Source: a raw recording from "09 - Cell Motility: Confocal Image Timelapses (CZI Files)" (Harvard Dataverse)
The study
Cells with a constitutive red reporter were imaged hourly in hydrogels (3D culture inferred) to track motility. Species, cell type and gel composition are unstated. The conditions are Control, Stiff and CondMed (inferred: untreated, stiffened gel, conditioned medium), each with three gels and three fields per gel, in four sessions.

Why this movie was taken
It is one routine recording of that set, not chosen for what it shows: CondMed, gel 1, field 1. Left, grey: red reporter, maximum projection of 27 planes (nominal step 5.67 µm), so depth is lost. Right: the same signal in red over brightfield (middle plane only), used to track gel drift. Both panels show one 639 µm field, 1.07 µm/pixel, 10x/0.30. Nine frames, 1 h apart, span 8 h, labelled hours 37-45 (file clocks suggest about 2 h later). Hour 0, treatment timing and dose are unknown. Contrast is fixed within the movie and the brightest parts saturate. Drift in xy and focus is uncorrected: shared motion is gel or stage drift, and cells may brighten or fade by moving into or out of the imaged depth. Lack of red does not prove lack of reporter. Large round brightfield outlines are unidentified.

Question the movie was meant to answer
Do individual cells change position or shape over 8 h, beyond motion shared by the whole field?

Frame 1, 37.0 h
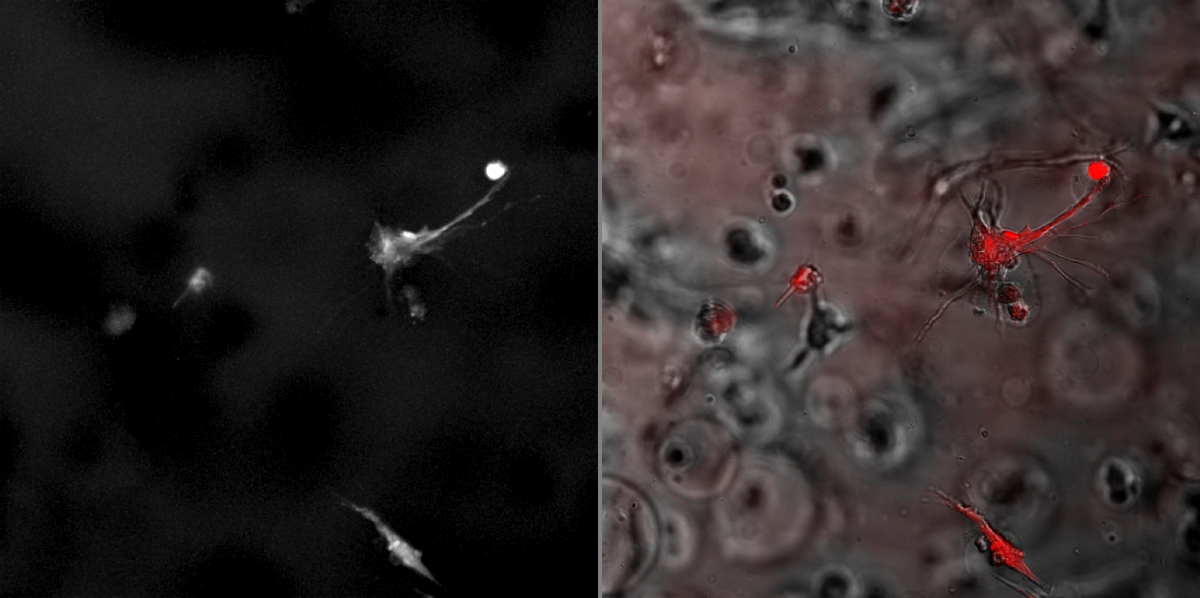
These cells live embedded in a hydrogel and make a red reporter constitutively, so its signal outlines cell bodies and processes rather than reporting a response. In other 3D gels, a cell moves by pushing out actin-driven protrusions, gripping the matrix and contracting its rear. Where the mesh is tight, it must also squeeze through, deform or degrade it. The recording asks whether cells under presumed conditioned medium, whose secreted factors might alter this cycle, travel or reshape over 8 h beyond any drift of the gel.

At 37 h the population is already diverse. A central cell, or tight cluster, has spread into a star, with fine processes radiating from its body and one thick arm reaching toward a small, round, intensely bright body. That body could be a rounded living, dividing or dying cell, and the projection cannot prove contact. Toward the lower edge, a spindle-shaped cell is stretched along one axis, a shape compatible with migration. To the left, a small cell extends a short spike beside a branched cell with little detectable reporter, while another reporter-positive cell stays rounded. Some cells have therefore evidently found a matrix they can extend into, but long processes may simply anchor them; one frame cannot show movement.

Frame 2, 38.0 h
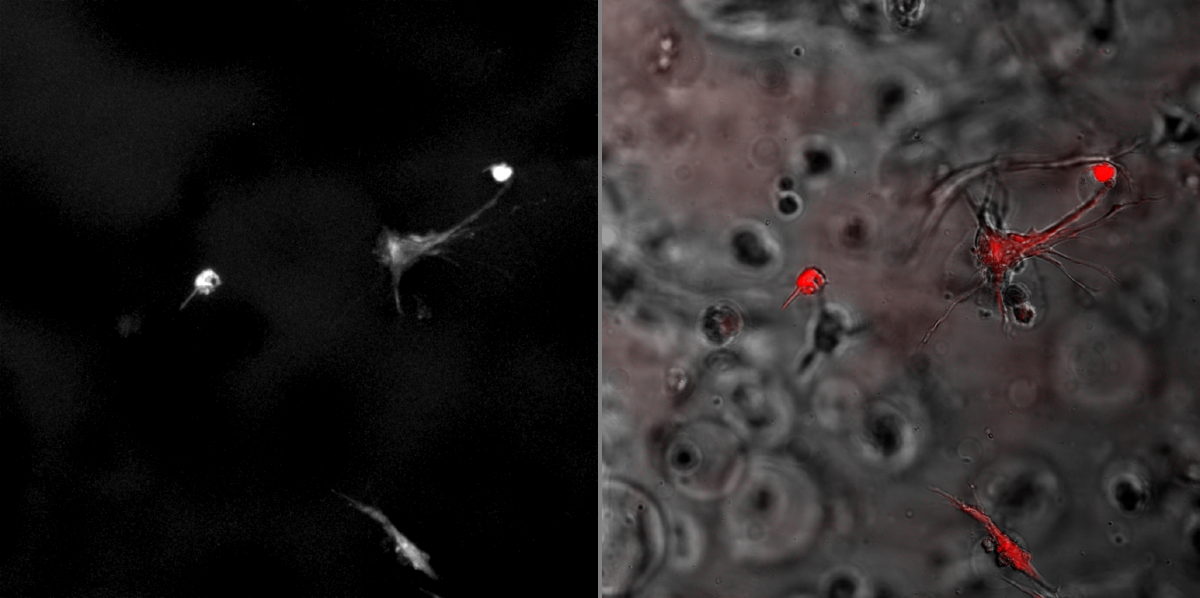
The cells mostly hold their ground over this hour. The star-shaped cell, the spindle cell and their unlabelled neighbours all shift together by roughly 7 µm, so the gel or stage has moved and no clear migration remains beyond that. The star keeps its long arm and radiating processes and the spindle keeps its axis, as expected if adhesions hold these extensions under tension, though slow remodelling could be missed. The compact bright spot at the base of the star's arm is gone; it may have been a separate small body or a local thickening.

The small spiked cell brightens strongly and now shows a dark inclusion, perhaps a vacuole or nucleus excluding reporter. Its spike persists. Meanwhile the rounded cell to its left and the bodies below the star fade. Such opposite changes, with sharper detail in the spiked cell, fit a focus shift better than altered expression. The intense round body has neither divided nor spread.

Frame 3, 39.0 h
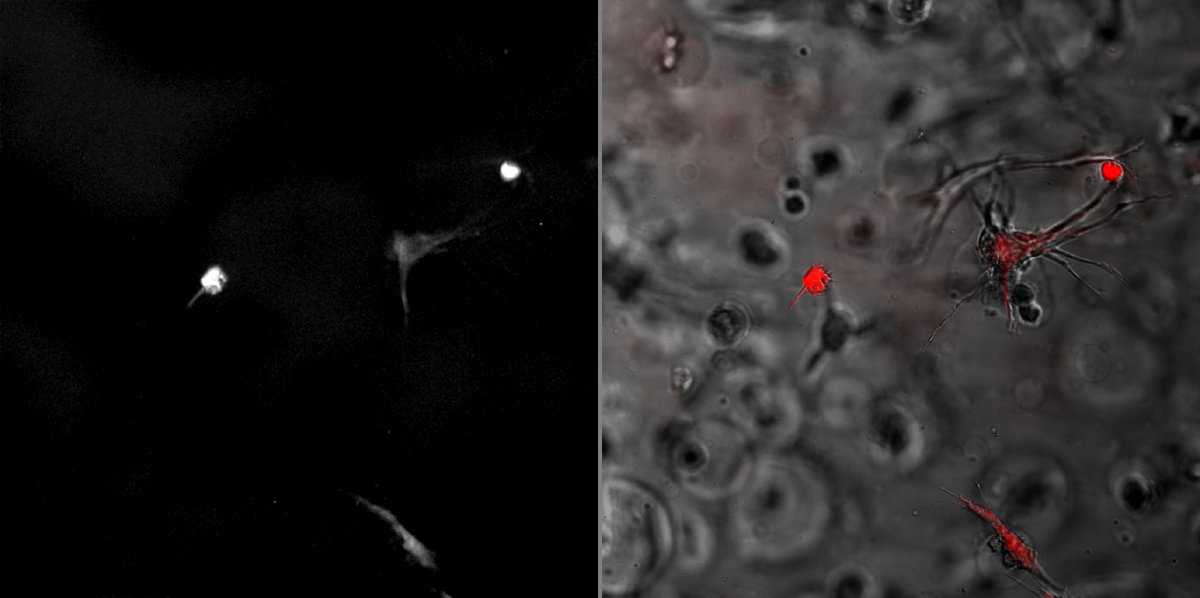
The cells still stay put: the star-shaped cell, the spiked cell and the intense round body drift together by about 7 µm while keeping the same spacing, so any independent migration is below a few micrometres. The star's reporter dims, yet its long arm and fine processes remain in brightfield. It has therefore not retracted, and its adhesions probably still hold those extensions in place.

The spiked cell offers the best candidate for local activity. It keeps its long spike, whose tip still lies about 38 µm from the centre of the body, while a more evident fringe of short projections surrounds that body. This could be filopodia probing the gel, or retraction fibres left as the cell rounds, but the whole cell is also coming into sharper focus, which alone could reveal the fringe. The dark inclusion is harder to see in the very bright body but persists in the same place, opposite the spike. A nucleus or vacuole that excludes reporter remains a good explanation.

Above the star, a faintly reporter-positive branch becomes visible at the end of the arched process, either extending or entering focus. The round body has not divided.

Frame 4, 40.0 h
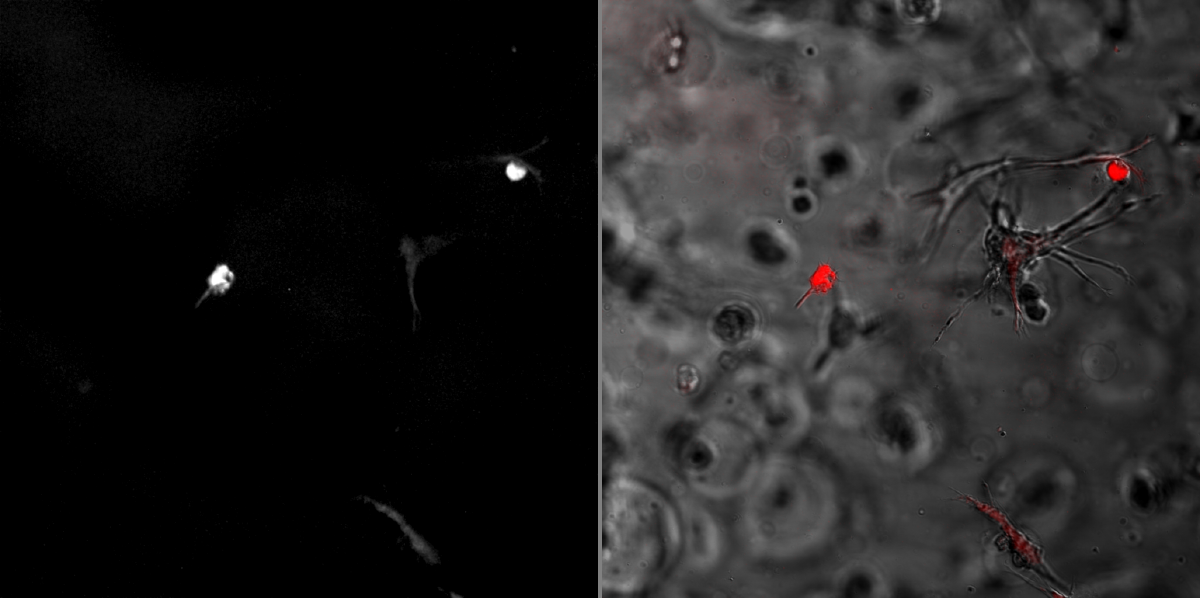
The cells remain anchored: the spiked cell, the star, the round body and the unlabelled branched neighbour all shift together by about 6-8 µm, leaving no clear migration. The spiked cell comes closest to the focal plane this hour, so its angular body, its spike and the fringe of short projections are all finely drawn. The dark spot opposite the spike is clear again where it lay before. A gap that stays in one place from hour to hour fits a nucleus or vacuole excluding reporter better than a notch opened by contraction, so nothing here requires active reshaping.

The star's reporter dims further, and the spindle's by a similar amount, yet the star's thick arm and fine processes stay sharp in brightfield, so they have not retracted. The spiked cell and round body remain bright; bleaching, which should reach every cell, therefore explains the loss poorly, although saturation could hide modest fading. The star's remaining reporter is confined to its central body and one downward process, as if the depth giving signal were moving through the cell. Its sharp brightfield body leaves that uncertain. Reporter now marks a forked end of the arched process beside the round body. Brightfield already showed most of that process, so improved visibility is likelier than new outgrowth.

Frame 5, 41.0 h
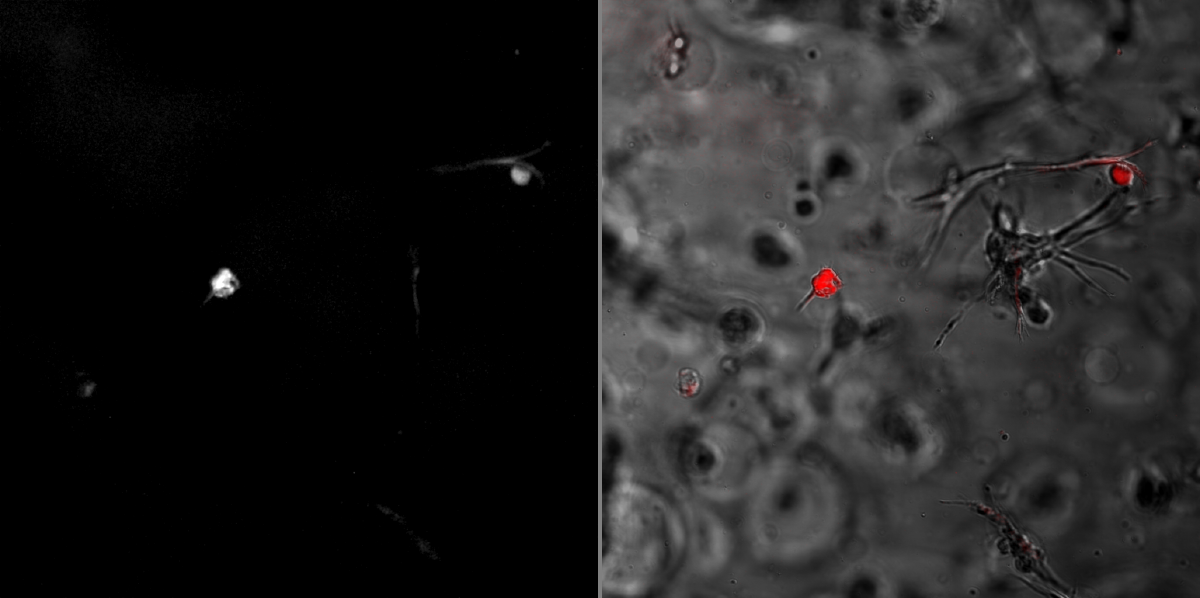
The cells again hold their positions: the spiked cell, the round body and the unlabelled branched neighbour all shift together by about 5 µm, leaving no clear migration. The spiked cell's outline looks smoother, but its reporter-filled body is no less elongated, so rounding under greater cortical tension is not established. Reporter fills about 10 µm less of its spike, yet in brightfield the spike reaches as far as before. The dimmer tip is therefore not evidence of retraction, and the spike probably stays anchored.

The spindle cell's upper end is forked. One fine branch now stands out while its neighbour, sharper in earlier hours, becomes faint. Both branches could already be made out at 37 h, so focus passing from one to the other explains this better than new protrusion, and could also make the body look lumpier.

Reporter dims in the spindle, the star's body and the intense round body, while it strengthens along the arched process and in a second, smaller rounded cell below the one that faded earlier. Cells in control gels also dim modestly over these hours, so part of the loss is probably common to the recording session. The near-complete loss in the star beside gains elsewhere still points to a shared depth shift. The star's arms have not retracted.

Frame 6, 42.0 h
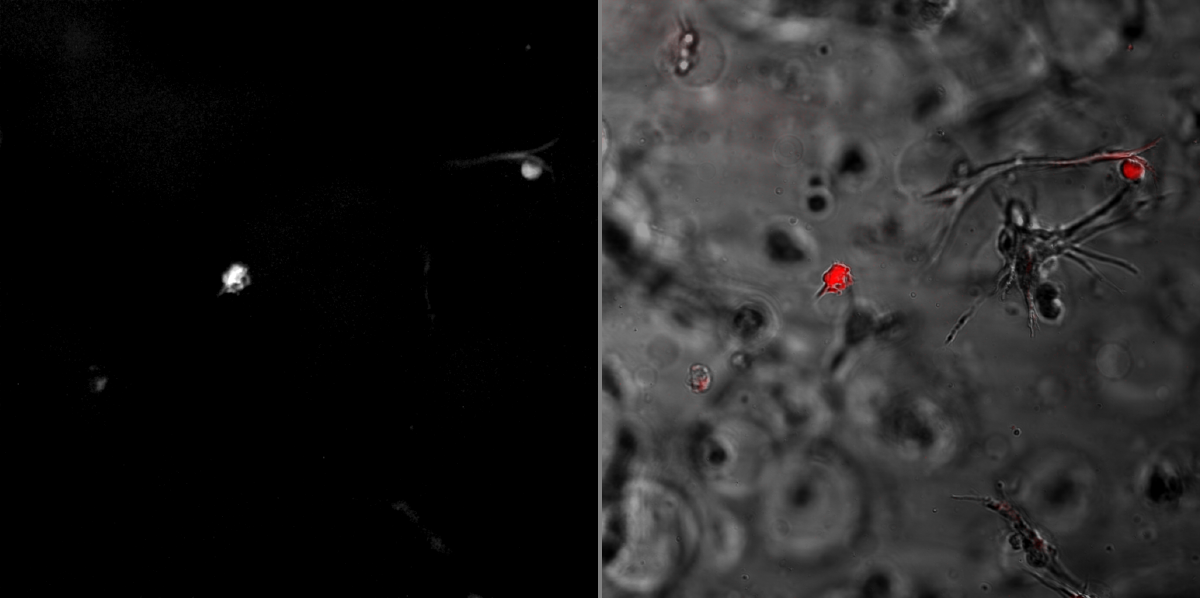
The cells hold their places through a larger jump of the field, about 13 µm and nearly three times the previous hour's drift. The spiked cell's body, the small rounded cell and the unlabelled branched neighbour all share that motion. The spiked cell's long process looks shorter at first glance because its outer half loses contrast, but a pale outline still reaches as far from the body as before, about 38 µm from its centre, and the reporter's tip moves back by only about 3 µm. The cell therefore probably keeps this process extended and anchored rather than reeling it in; a process tilted in depth would lose contrast this way as focus passes along it.

The body becomes more angular, with notches and small bulges opposite the spike. Reporter in most other cells hardly changes this hour, so the depth shift has almost paused and a cortical change driven by actomyosin is possible. The altered contrast of the process shows that focus was not perfectly constant, so this remains a candidate. No net migration follows.

The spindle cell keeps its fine upper process, so that was not a one-frame flicker. The star's last reporter fades while its arms persist, and the round body remains undivided.

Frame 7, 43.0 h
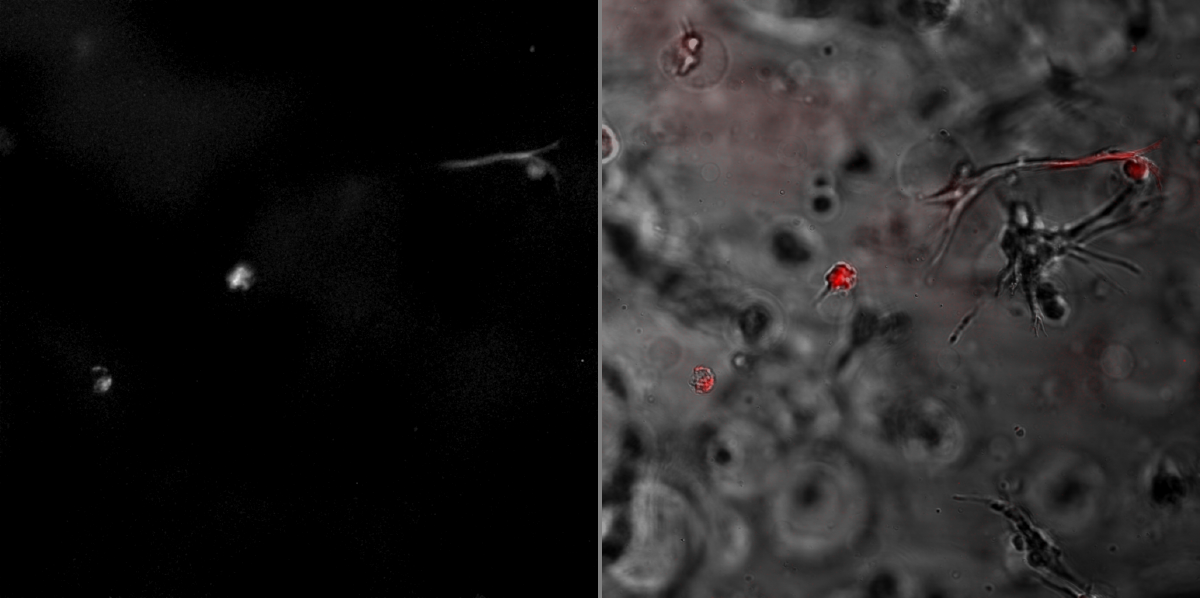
The spiked cell stays anchored with its process extended. Its body shares the field's drift of roughly 4-5 µm, and the process shows again along its whole length in brightfield, with its tip as far from the body as it was in the earlier hours. Reporter has nevertheless vanished from the process and become patchy in the body, whose upper edge looks smoother. Cortical rounding could contribute, but the body now has the bright, blurred rim of a cell leaving focus, which is the likelier cause.

The small rounded cell brightens and shows granular, unevenly distributed reporter without spreading. Reporter also strengthens along the arched process, while it fades in the round body and nearly disappears from the star and spindle. Both spread cells keep their main processes in brightfield, so reporter loss does not mean retraction. These opposite changes again favour a depth shift over altered expression. No cell clearly migrates, and the round body remains undivided.

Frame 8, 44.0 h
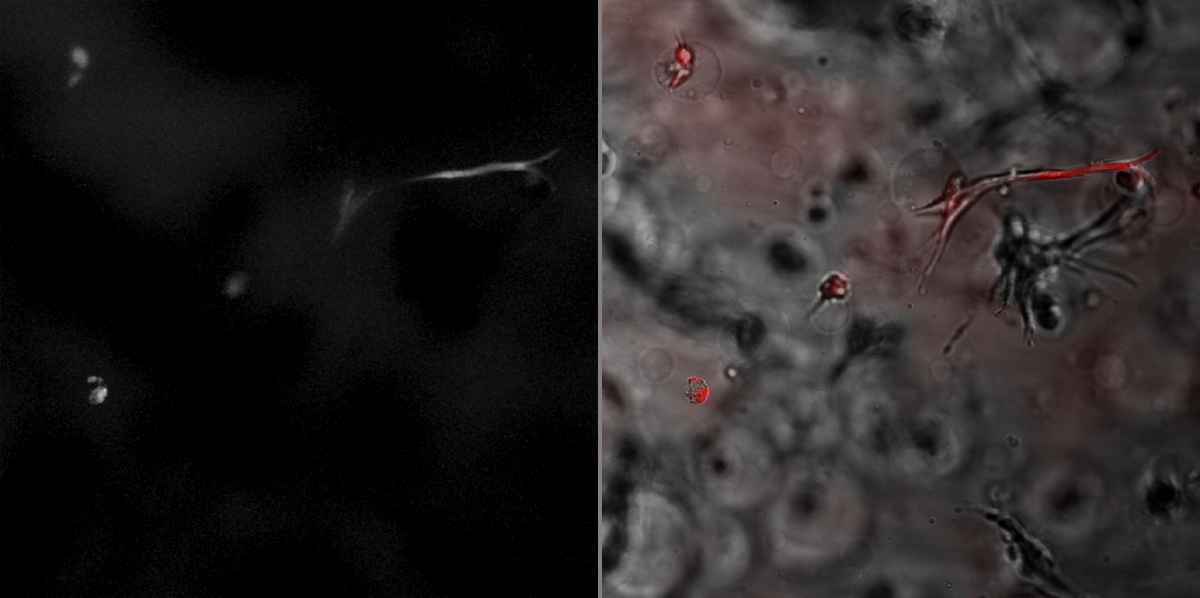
The cells stay anchored while the field jolts: the spiked cell, the small rounded cell and the round body all shift together by about 12-14 µm, in a direction quite different from the earlier drift. Such a sudden shared change of course belongs to the gel or stage, not to cells steering together. The spiked cell's process keeps its length, while its body blurs and its reporter dims sharply, as expected when a cell leaves focus.

Reporter now fills the arched process and the branches at its far end, suggesting one long cell with extensions at both ends. Brightfield showed those branches before, so this is not new growth. The spiky cell at upper left also brightens as it comes into focus, while the round body loses nearly all its reporter yet remains round and undivided. A depth shift still explains these opposite changes best, though reporter loss from a dying round body cannot be excluded. The star keeps its main arms, which blur along with its body.

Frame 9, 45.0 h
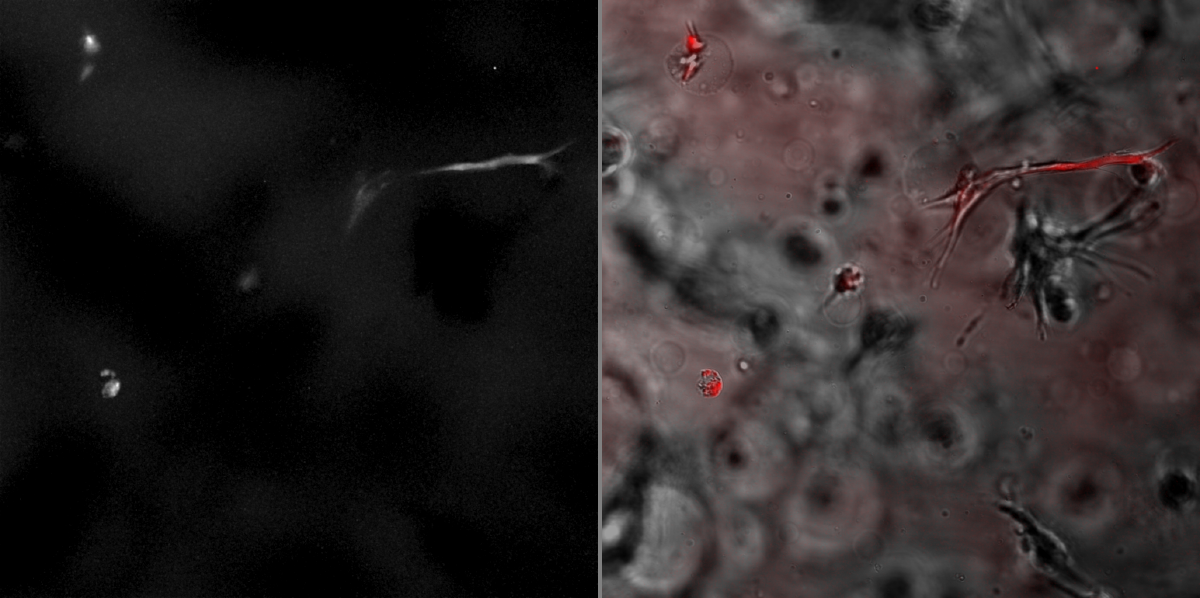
The cells finish as they began, anchored within a moving gel. The spiked cell, the small rounded cell and the unlabelled branched neighbour all shift together by about 16 µm, the largest hourly displacement so far, but much of it undoes the previous jolt: the net movement over the last two hours is only 8-10 µm. The spiked cell's process still has the length it had at 37 h. Its body looks lumpier, but its reporter is now a faint blur without structure, so loss of focus explains the lumps better than blebbing or stress.

In the upper-left cell, reporter now fills the upper part of the body at the base of an upward spike. Brightfield already showed that spike some hours earlier, so this is a better focal position rather than new protrusion. The spindle's fine upper process becomes hard to see as the whole cell blurs. The arched cell and star keep their main extensions, and the round body remains undivided.

Over 8 h, no cell clearly migrates independently. Most apparent shape changes follow each cell's passage through focus. Tracked cells in two control gels also held their positions, so the lack of movement here cannot be credited to conditioned medium.

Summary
These cells live in a gel that both supports and confines them. In other 3D matrices, cells travel by protruding, gripping the matrix, contracting and making room to pass, sometimes by degrading it (PMC6158345). Here they stayed in place. At 37 h a star-shaped cell or cluster, a spindle cell and a small spiked cell had already extended processes, while other cells were round. Through 45 h the central cells moved together by about 50 µm, carried by gel or stage drift that included a sideways jolt at 44 h, largely reversed an hour later. The spiked cell's process kept its length throughout, its tip about 38 µm from the centre of the body, so it probably stayed anchored.

Reporter faded from the star, spindle and round body as it appeared in the arched cell, a small rounded cell and the upper-left cell. Each cell was brightest near the time its brightfield image was sharp, and the star itself blurred by 44-45 h, so a shift in depth is the best explanation. It is unexpected for a deep projection, and the signal behaves more like a thin section. Control gels also dimmed modestly until about 42 h and then recovered, so part of the fading is common to the session.

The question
The movie answers partly. No cell clearly travels on its own: the spiked cell and round body keep their spacing to within a few micrometres. The measurement can detect migration, because in another conditioned-medium gel a cell moved about 30 µm in one hour relative to its neighbours. The drift here is not uniform. The upper-left cell shifts about 37 µm and round outlines at lower left 60-70 µm. In the upper third of the field, structures focused early moved about 60 µm and those focused late about 40 µm, so layers of the gel probably slide past one another. Slow migration could hide in this. The best shape candidate is the spiked cell's more angular body at 42 h, when reporter elsewhere hardly changed; most other changes follow focus. Tracked cells in two control gels also held their positions, so staying put is not evidence of an effect of conditioned medium.

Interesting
First, the arched cell may be stretched. Between 37 and 45 h its left half shifts roughly 15 µm less than its right fork. Active extension could do this, but the left half moves like the upper-left cell, which comes into focus at the same time, and the fork moves like the round body. Gel layers shearing with depth are therefore likelier to be responsible. Embedded beads and full z-stacks would separate cell elongation from gel strain.

Second, the star's lower-left process looks beaded from 39 h, and a distal piece appears separated from 43 h. Local retraction, fragmentation or stress could produce this, but the gap opens where the process had already turned pale while losing focus. Confidence is low. A membrane dye, a viability or caspase marker and a reduced-light control would test it.

Third, the round body stays between the star's arm and the arched cell's fork while losing reporter, without visibly dividing. Its signal holds steady at 41-42 h, when other cells' signals pause too, which favours depth over death. It may still be a dying or captured cell, or merely a neighbour overlapping in projection. The persistent association is fairly certain, contact is not. High-resolution 3D imaging with membrane and death markers would decide.

